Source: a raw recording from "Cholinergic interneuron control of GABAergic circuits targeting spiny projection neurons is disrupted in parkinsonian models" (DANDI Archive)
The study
The authors ask how striatal cholinergic interneurons, which release acetylcholine, control GABAergic circuits acting on spiny projection neurons, in healthy mice and Parkinson's disease models.

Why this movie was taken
It is one of many repeated trials, across fields, slices and mice, collected to compare electrically evoked acetylcholine release between control and model animals; it was not chosen for what it shows. This is a control: male C57BL/6 mouse 3, slice 2, field 5, trial 3, in a live 280 µm sagittal slice. Any drug in this trial is not given here. Two-photon imaging (920 nm) of GRAB-ACh3.0, a membrane sensor that brightens when it binds extracellular acetylcholine. Left: fluorescence, fixed contrast. Right: dF/F against the 3 s before the pulse, from -20% (black) to +150% (white). The disc is 50 µm across (0.13 µm per displayed pixel); corners and central dot are unscanned. 176 frames, about 0.05 s apart, 0 to 8.991 s. One electrical pulse is logged at 4.95 s, from a bipolar electrode outside the field. Spatial and 3-frame temporal smoothing blur fine detail and timing; flicker is photon noise; motion and bleaching are uncorrected. No structures are labelled.

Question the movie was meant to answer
Does sensor fluorescence change around the single pulse and, if so, when, where and for how long?

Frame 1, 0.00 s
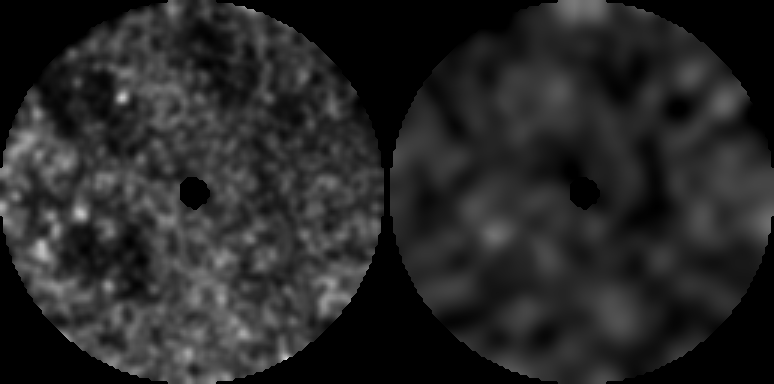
The striatal neuropil in this slice is a dense mesh of spiny projection neuron dendrites, glia and axons, threaded by the highly branched axons of sparse cholinergic interneurons. In other work these interneurons fire spontaneously even in slices, release acetylcholine onto muscarinic and nicotinic receptors, and have their signal cut short by abundant acetylcholinesterase. GRAB-ACh3.0, built on a muscarinic receptor, reports the acetylcholine reaching the membranes that carry it. The coming pulse should depolarise local axons, cholinergic ones among them, so the trial tests how much transmitter they release together and how quickly it is cleared.

For now the tissue is unstimulated, nearly 5 s before the pulse. Sensor-bearing membrane fills most of the field as fine, grainy fluorescence, as expected of processes too thin to resolve. It leaves several dim patches, some roughly 10 µm across, which are probably cell bodies whose interiors lack membrane sensor, although vessels or fibre bundles could look similar. The dF/F map averages about 6% above the later baseline, with scattered patches of both signs that a single, less smoothed frame cannot separate from spontaneous release. Resting fluorescence combines sensor abundance with any ambient acetylcholine, so it does not by itself show how much tone the interneurons maintain.

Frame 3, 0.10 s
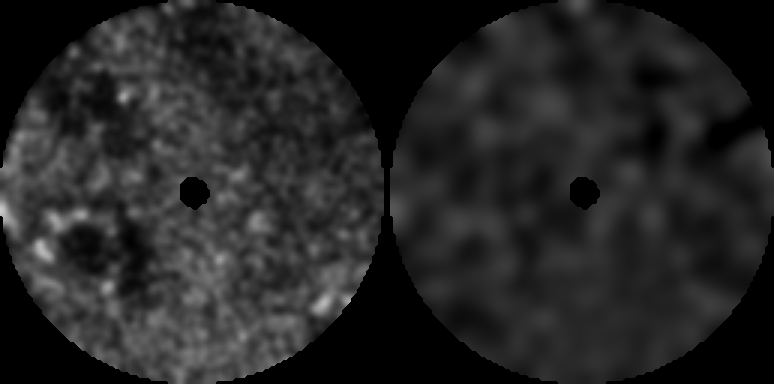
The cholinergic network remains at its unstimulated resting state, with no release event detectable above noise in these 0.1 s. The weak dF/F patches of the first frame fade or shift rather than building up or spreading, so they were probably photon noise rather than local puffs of acetylcholine. A negative streak at the field's edge deepens slightly, but one small edge patch cannot be read as a fall in transmitter, and slight tissue movement could produce it.

The dim patches hold their positions while the fine grain around them flickers, confirming them as real structures. One is partly bordered by brighter sensor-bearing membrane, which fits a cell body wrapped in labelled neuropil or outlined by its own plasma membrane. Interneurons may still be firing spontaneously: a steady acetylcholine tone would be absorbed into the baseline, and small release could hide within this noise.

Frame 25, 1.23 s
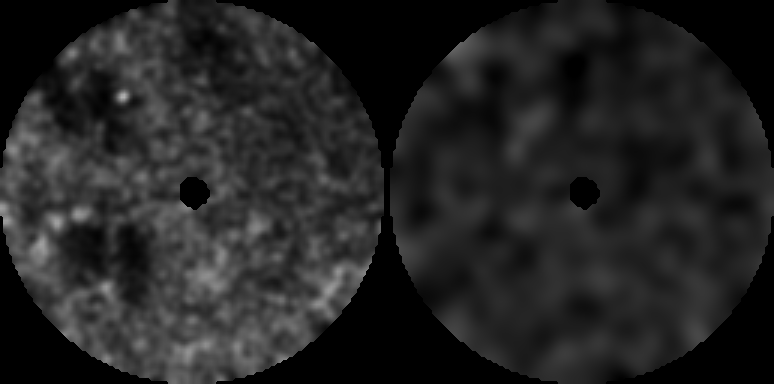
The cholinergic network stays in its unstimulated state for another 1.1 s, with no acetylcholine transient resolved above noise. Faint dF/F patches appear in new places from moment to moment and neither persist nor spread, and the negative edge streak noted earlier is gone by 0.31 s, so it was not a lasting loss of signal. These moments precede the 3 s baseline window, and the field average sits slightly above it, sinking from about 5 to 6% to about 3%. Slow bleaching or settling after imaging begins would do this; a gradual fall in ambient acetylcholine cannot be excluded, but no release event is needed.

A small bright spot beside one of the probable cell bodies holds its place throughout, without a matching sustained dF/F rise. It is therefore more likely a stable structure, perhaps a sensor-rich membrane fold or an autofluorescent granule, than a site of ongoing release. Asynchronous firing by the interneurons could still sustain a tone, since dF/F reveals only departures from it.

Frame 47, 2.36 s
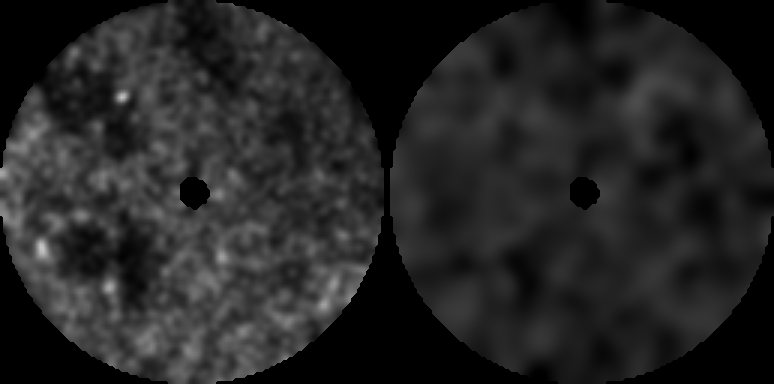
The cholinergic network remains unstimulated, and no acetylcholine transient stands out from noise over these 1.1 s. dF/F patches, including the faint arc at 2.36 s, appear in different places at successive moments without growing or spreading. In other work GRAB-ACh3.0 switches on in roughly 0.1 s but releases its ligand more slowly, so a substantial release event should outlast a single moment in one place. That makes noise the likelier explanation, although release from a few varicosities could be averaged away.

The probable cell bodies keep their positions and outlines, as does the bright spot beside one of them. Small bright points bordering the paired dim patches also recur, so they are probably sensor-rich membrane or autofluorescent granules. The tissue shows no obvious swelling or drift. From about 1.95 s the movie is inside its own baseline window, so a near-zero average dF/F is now partly built in and says less about steady tone.

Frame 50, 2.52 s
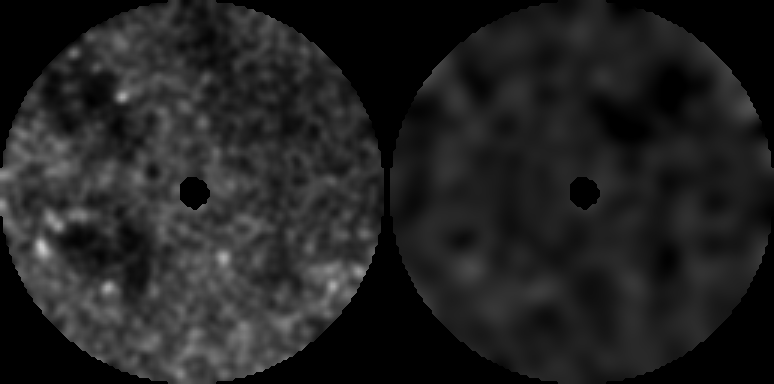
The cholinergic network shows no resolved acetylcholine release in these 0.16 s, still about 2.4 s before the pulse. The faint dF/F arc at 2.36 s breaks up by 2.41 s and is gone by 2.47 s. That supports reading it as noise, because acetylcholine bound to this sensor should unbind more slowly.

Negative dF/F patches, the longest roughly 10 µm, appear over the neuropil on the same side of the field at 2.47 to 2.52 s, where resting fluorescence also looks slightly dimmer. A pause in interneuron firing could lower ambient acetylcholine, but it should affect a wider area and appear gradually as the sensor unbinds. Photon noise, carried across neighbouring frames by the temporal smoothing, or a slight focus shift is more likely. The probable cell bodies and the bright points beside them stay in place, so there is no obvious sideways movement of the tissue.

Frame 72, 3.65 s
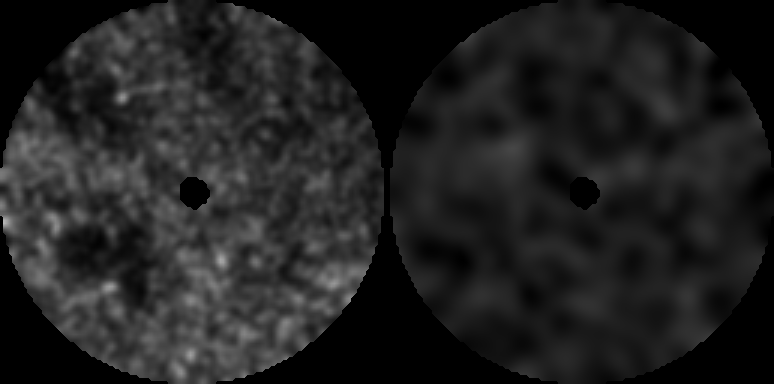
The cholinergic network stays at its resting level for another 1.1 s, with no acetylcholine release resolved above noise. The negative patches over the neuropil have gone by 2.72 s, so they were a brief fluctuation and not a lasting pause in acetylcholine tone. The most suggestive change is a faint positive area toward one edge of the field, about 9 µm across, that reaches about 20% dF/F at 2.83 to 2.93 s and has faded by 3.08 s. A small spontaneous release could look like this, but it is no stronger than the flicker elsewhere, so noise is likelier.

The paired dim patches are separated by a thin brighter strip in several frames, clearest from 2.72 to 3.08 s, which fits two neighbouring cell bodies with sensor-bearing membrane or neuropil between them. At 3.65 s a fine line seems to run from the bright spot beside another probable cell body. It could be a thin process, but it is not clear in the earlier frames and may be a chance alignment of noise.

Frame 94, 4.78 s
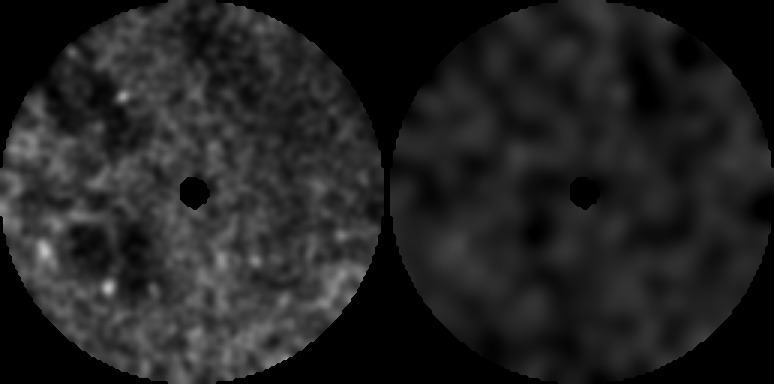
The cholinergic network reaches the last moments before the pulse, 0.17 s away, still without a resolved acetylcholine transient. Faint dF/F patches of both signs change place between successive moments and show no upward or downward trend. The interneurons may still be firing, but nothing here shows them synchronised enough to raise acetylcholine across the field. Their axons probably hold releasable vesicles that a shared depolarisation could recruit together. A rise after the pulse that is widespread and lasts several frames would therefore stand apart from this flicker.

The fine line beside a probable cell body at 3.65 s does not recur, so it was probably noise rather than a process. The bright spot there persists, as do the paired dim patches and the strip between them. Two points bordering that pair look sharper at 4.78 s, but no clear dF/F rise stands out there, so they do not indicate local release.

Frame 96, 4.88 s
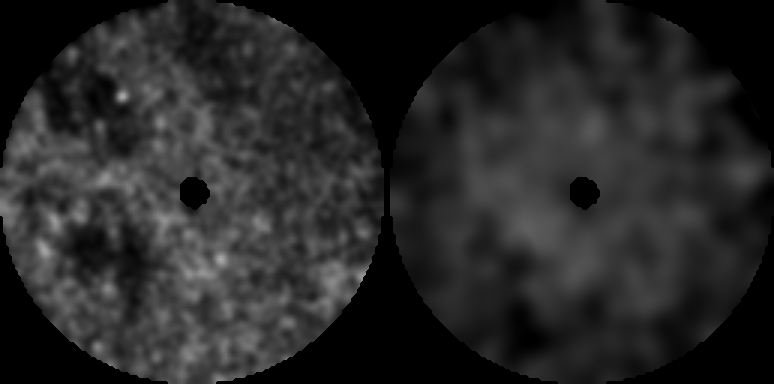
Acetylcholine release is probably beginning to show as cholinergic axons respond together to the pulse. The dF/F map stays near zero at 4.83 s, then rises by roughly 20 to 30% across much of the central neuropil at 4.88 s, broader than any earlier flicker. The sensor cannot respond before the pulse logged at 4.95 s, but temporal smoothing can carry the first post-pulse signal into this frame. A spontaneous synchronous release or a brief focus shift remains possible until later frames show whether the rise grows and lasts.

The edges lag behind the centre, but this need not mark a central release site or outward diffusion: if the scan spirals inward, the centre was simply sampled later, after the pulse. The bright points beside the paired probable cell bodies fade while the spot by the other cell body persists, so slight movement or noise there is possible; such small losses would not explain the broad rise.

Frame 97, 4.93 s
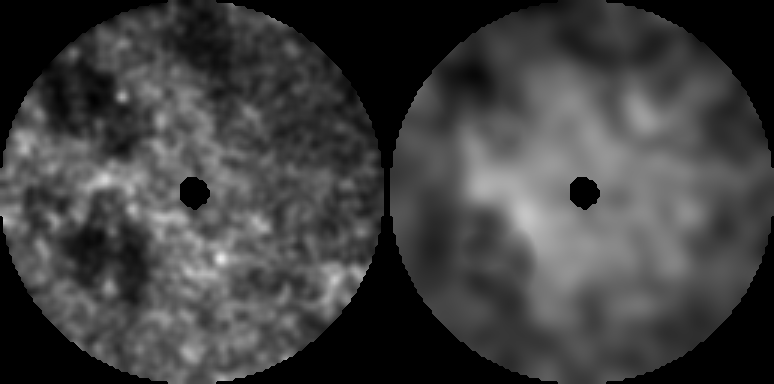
The cholinergic axons have very probably released acetylcholine together in response to the pulse. The central dF/F rise noted at 4.88 s strengthens within one frame to roughly 60 to 80%, with local peaks near 100%, and most of the edge is now positive too. This growth makes chance flicker unlikely. The pulse falls within this frame's scan, and smoothing mixes in the next frame, so onset and rise speed cannot be read exactly.

The signal follows the neuropil: its strongest band runs alongside the paired dim patches, whose interiors rise much less. That supports their being cell bodies with little sensor inside, and fits release from many varicosities acting on the surrounding membranes. The band could mark denser release sites, or only more responsive sensor. The weaker edge still fits a scan that reaches the centre later, so it does not show spread. The cell bodies and bright spot hold position, which argues against gross movement as the cause.

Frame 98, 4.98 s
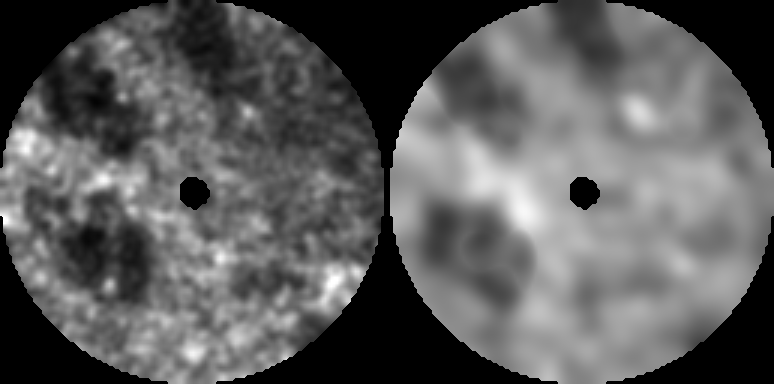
Acetylcholine released by the cholinergic axons now reaches sensor throughout the neuropil. The outer field catches up sharply, from roughly 20 to 40% to about 70 to 90% dF/F, while most of the centre rises only modestly. This supports the earlier view that the edge lag came from scan order, not outward diffusion, and suggests many varicosities released almost together. Temporal smoothing still hides the true rise time.

The probable cell bodies now stand out, rising only about 20 to 40% on the map. The map damps dim areas, which exaggerates this: their fluorescence itself rises by roughly 45%, still well below the neuropil. Their resting signal probably includes more that cannot respond, such as autofluorescence or internal sensor shielded from extracellular acetylcholine. Faint ring-like detail within the pair may be plasma membrane or noise.

The band beside the pair nears 140%, as does a small spot across the field, both already raised at 4.93 s. They could mark dense release sites, weaker local breakdown by acetylcholinesterase, or better sensor exposure. The cell bodies hold position, so gross movement does not explain the rise.

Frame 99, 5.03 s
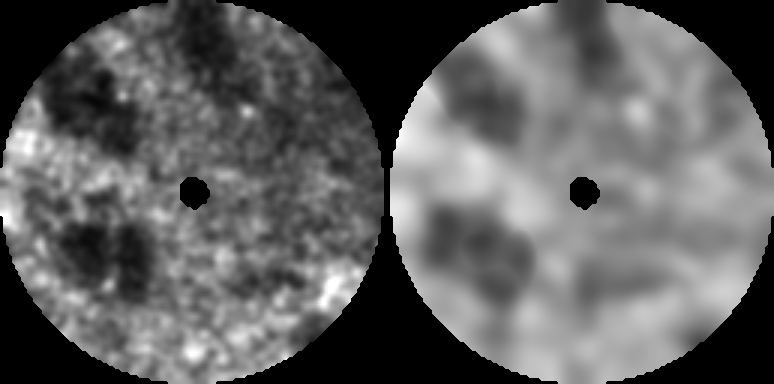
The acetylcholine response is near its peak: the sensor's rapid rise has given way to a plateau. This frame's smoothing now draws only on frames finishing after the pulse. The outer neuropil climbs slightly further, to roughly 80 to 100% dF/F, while the centre holds or slips to about 70 to 80%. Later sampling of the centre still explains this better than outward spread. Release is probably largely over, with acetylcholinesterase already cutting free transmitter while bound sensor keeps glowing; the frames cannot separate these steps.

The inner part of the band beside the paired cell bodies softens from near 140% to about 115%, while its outer part, at the field margin, climbs to about 120 to 140%. As a whole, the neuropil between the edge cell body and the pair stays at roughly 105% against 80% elsewhere, as at 4.98 s, so its lead is more than chance flicker. Dense release sites, weaker breakdown or more responsive sensor could each produce it.

The probable cell bodies stay weakly responsive and in place. The bright spot beside the edge cell body gains only about 20%, so it is more likely an autofluorescent granule than sensor-rich membrane. A fainter elongated dim patch in the neuropil also responds less, so it may be another soma or a fibre bundle.

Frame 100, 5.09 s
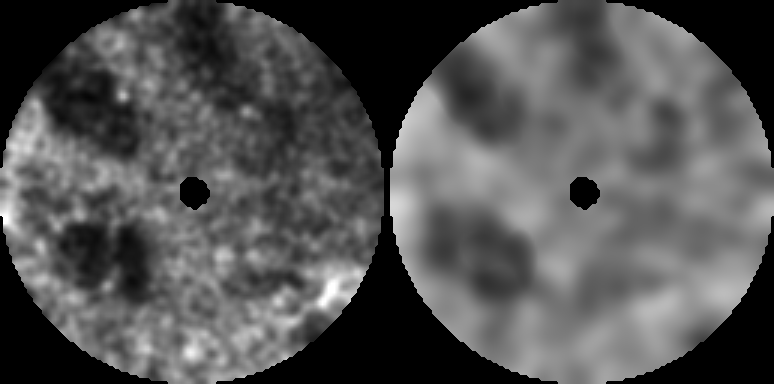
Acetylcholine's signal has passed its peak and is starting to fall, as clearance begins to outpace any remaining release. Most of the outer neuropil drops from about 80 to 100% dF/F to roughly 70 to 80%, and much of the centre slips to around 60 to 70%. Because the fall is shared across the neuropil, local noise is unlikely, but one step cannot set a decay rate. Acetylcholinesterase has probably removed much of the free transmitter, but sensor unbinding also delays the fall, and the frames cannot apportion it between them.

The band beside the paired cell bodies falls to about 90% but stays stronger than most neuropil, so some regional difference survives. The small spot across the field has merged into its surroundings on the smoothed map, yet fluorescence at the spot itself is still about doubled, against a rise of roughly two thirds nearby. A genuinely local hot spot, about 2 µm across, therefore remains possible, though photon noise at this scale is large. Within the pair, a slightly more responsive patch lies near the bright strip between the cell bodies. It may be sensor-bearing membrane there, though noise could also produce it. The cell bodies have not moved.

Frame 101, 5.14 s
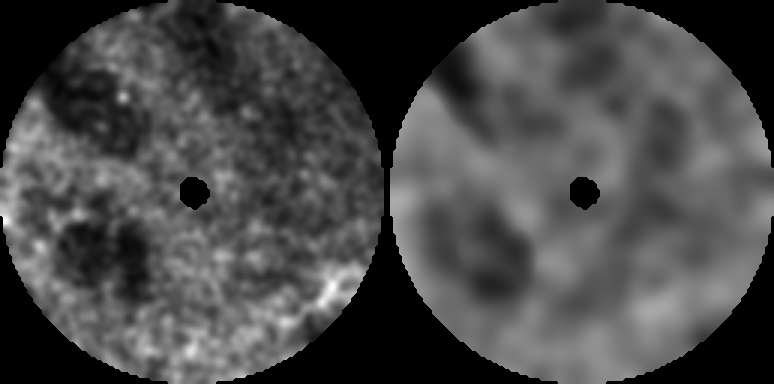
Acetylcholine's signal keeps falling across the neuropil, confirming that the decline seen at 5.09 s was not a one-frame dip. Much of the outer neuropil drops from about 70 to 80% dF/F to roughly 50 to 60%, and the centre to around 50%. With no new rise, clearance is outpacing any further release. In other striatal slices, a drug that inhibits acetylcholinesterase prolongs this sensor's response to a single pulse without clearly raising its peak (PMC13449880), so the enzyme probably helps set the fall seen here, with sensor unbinding also contributing.

The band beside the paired cell bodies falls faster, averaging about 57% with only small peaks near 80%, and loses most of its lead over the surrounding neuropil (about 51%). That argues against prolonged local release there.

In the probable cell body at the field edge, the weakly responding area narrows to a strip near or below zero along one side, while its inner end brightens. Acetylcholine is unlikely to redistribute so sharply there; noise over a dim baseline or slight tissue movement is likelier. The nearby bright spot holds its place, so any movement is small.

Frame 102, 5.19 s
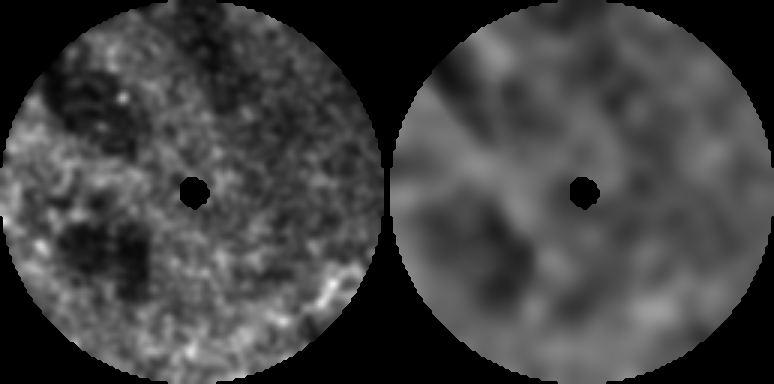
Acetylcholine's signal continues to fall for a third frame, with most neuropil now at roughly 30 to 50% dF/F, its median near 40% and about half its plateau value 0.16 s earlier. Clearance still outpaces any new release, with no sign of a second synchronous release by the interneurons. Acetylcholinesterase is probably removing free transmitter. The drop is quick compared with the unbinding of roughly a second or more reported for this sensor in cultured cells, so in this tissue the sensor must let go faster than that or be only briefly and partly bound; temperature and incomplete binding could both matter.

The band beside the paired cell bodies fades with its surroundings but stays slightly stronger. A patch of neuropil near the opposite edge remains near 80%, perhaps a denser release area, though temporal smoothing can carry noise forward too. The cell bodies still respond least. The near-zero strip along the edge cell body persists beside a brighter patch, a pairing that could reflect slight tissue movement or noise.

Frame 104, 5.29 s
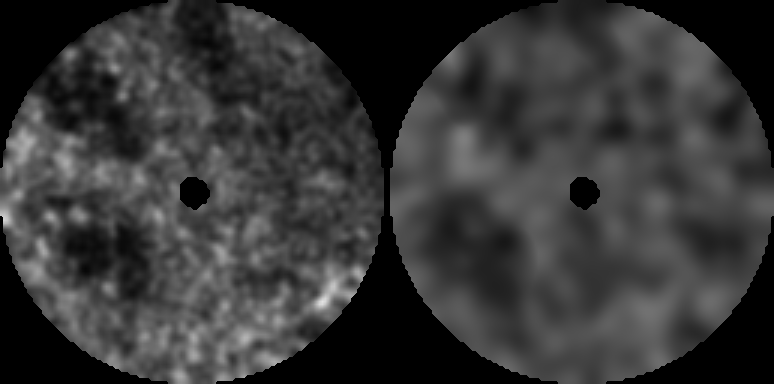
Acetylcholine's signal keeps fading, with most neuropil down to roughly 20 to 35% dF/F, still above its pre-pulse level. The loss per frame looks smaller than just after the peak, as expected when acetylcholine leaves a shrinking pool of occupied sensors. Acetylcholinesterase has probably cleared most of the released transmitter, and the interneurons show no second synchronous release. In other work, muscarinic signalling inside spiny projection neurons can outlast the transmitter, so this decay need not mark the end of its effects.

The neuropil between the edge cell body and the pair still leads, averaging about 40% against 26% elsewhere with a local peak near 60%, but the patch near 80% across the field drops to about 45 to 50%, weakening the case for prolonged release there. The near-zero strip along the edge cell body breaks into shifting patches by 5.24 s, so noise over a dim baseline is its likelier origin. The nearby bright spot dims at 5.29 s, perhaps through noise or a slight focus change.

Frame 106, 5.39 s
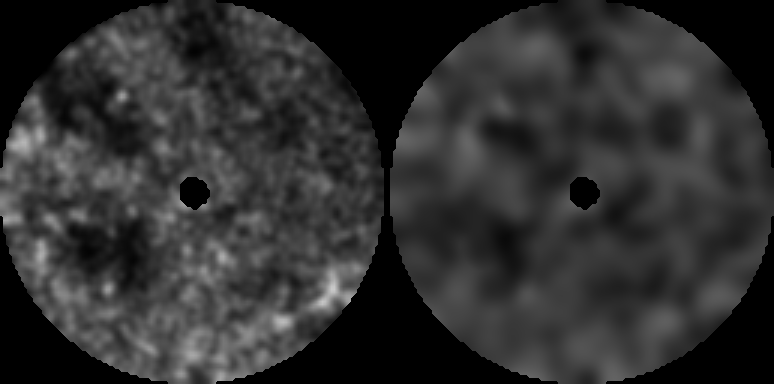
Acetylcholine's signal keeps draining away: most neuropil falls from about 20 to 35% dF/F to roughly 10 to 25%, about a fifth of its plateau 0.36 s earlier. The response has roughly halved every 0.15 to 0.2 s, so the decline is close to exponential, as expected if the interneurons released one brief burst and occupied sensors then emptied without substantial further release. Acetylcholinesterase probably keeps free transmitter low enough to limit rebinding, but the trace cannot separate enzyme action from sensor unbinding.

The neuropil between the edge cell body and the pair drops from about 40% to 20% and loses most of its lead, which argues against prolonged local release. The pair still responds least, near zero in places, but other low patches now shift between frames, so noise is overtaking real regional differences. The bright spot by the edge cell body is visible again from 5.34 s, so its dimming was temporary and not lasting movement.

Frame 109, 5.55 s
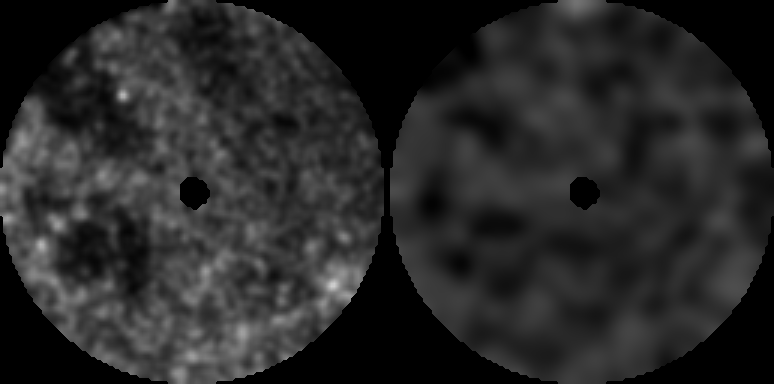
Acetylcholine's signal is approaching its resting level, with most neuropil falling from about 10 to 25% dF/F to an average of roughly 8% by 5.55 s. This is another halving in about 0.16 s, so the decay still looks close to exponential and gives no sign yet of a slow tail from prolonged release. The interneurons' single burst has probably been almost wholly cleared, chiefly by acetylcholinesterase, while the last occupied sensors empty. Residual transmitter cannot be separated from sensor lag.

Regional differences are now mostly lost in noise. Patches near or below zero appear over the probable cell bodies and parts of the neuropil, too irregular to mark a drop in tone such as a pause in interneuron firing would cause. A spot at the field edge brightens from 5.50 s to about 50%, beyond its neighbours. Late local release is possible, but noise or slight movement at a dim margin is likelier. The cell bodies and bright spot hold position.

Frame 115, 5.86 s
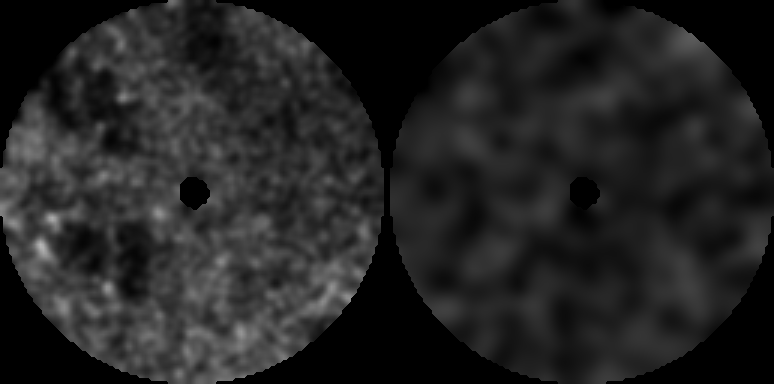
Acetylcholine's signal is now almost back to its resting level: average dF/F slips from about 8% to 1 to 2% by 5.86 s, some 0.9 s after the pulse. The loss per frame is now too small to follow through the flicker, so a weak, slow tail could still hide there. Acetylcholinesterase has probably cleared nearly all of the burst, and the interneurons show no second shared release. No field-wide dip below baseline appears so far, so a lasting pause in their firing after the pulse is not evident, though sensor lag could mask one.

The spot at the field edge fades by 5.70 s, and a faint rise near the centre from 5.65 to 5.81 s also disappears. Both fit noise carried across frames by smoothing better than late local release. The bright spot beside the edge cell body dims from 5.75 s while the strip within the pair sharpens, so a slight focus shift is possible.

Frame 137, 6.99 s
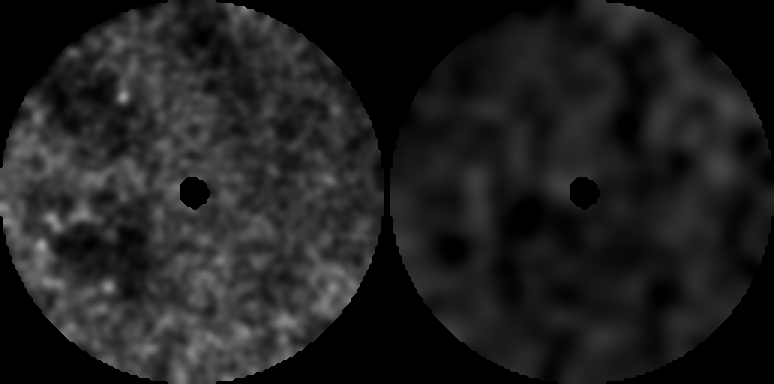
The cholinergic network has returned to its resting state and stays there, with average dF/F steady about 1 to 2% below the baseline from about 6.1 to 6.99 s, some 2 s after the pulse. No slow tail stands out, so the released acetylcholine has been cleared to the resolution of this trial, probably mostly by acetylcholinesterase, leaving sensor occupancy close to its earlier resting level. The small offset fits the slow loss of signal already under way before the pulse, such as bleaching, better than a pause in firing, because it does not recover. Neither a second shared release nor a distinct field-wide dip appears. Interneurons can pause and rebound after synchronous activation in other work, but a weak change in tone could hide in this noise, and a brief pause could have been covered by the decaying response.

Patches of both signs keep changing place: an arc beside a negative patch at 6.63 s is gone by 6.78 s, so it was probably noise and not local release. The bright spot beside the edge cell body is clear again from 6.06 s, so any focus shift suspected earlier was brief.

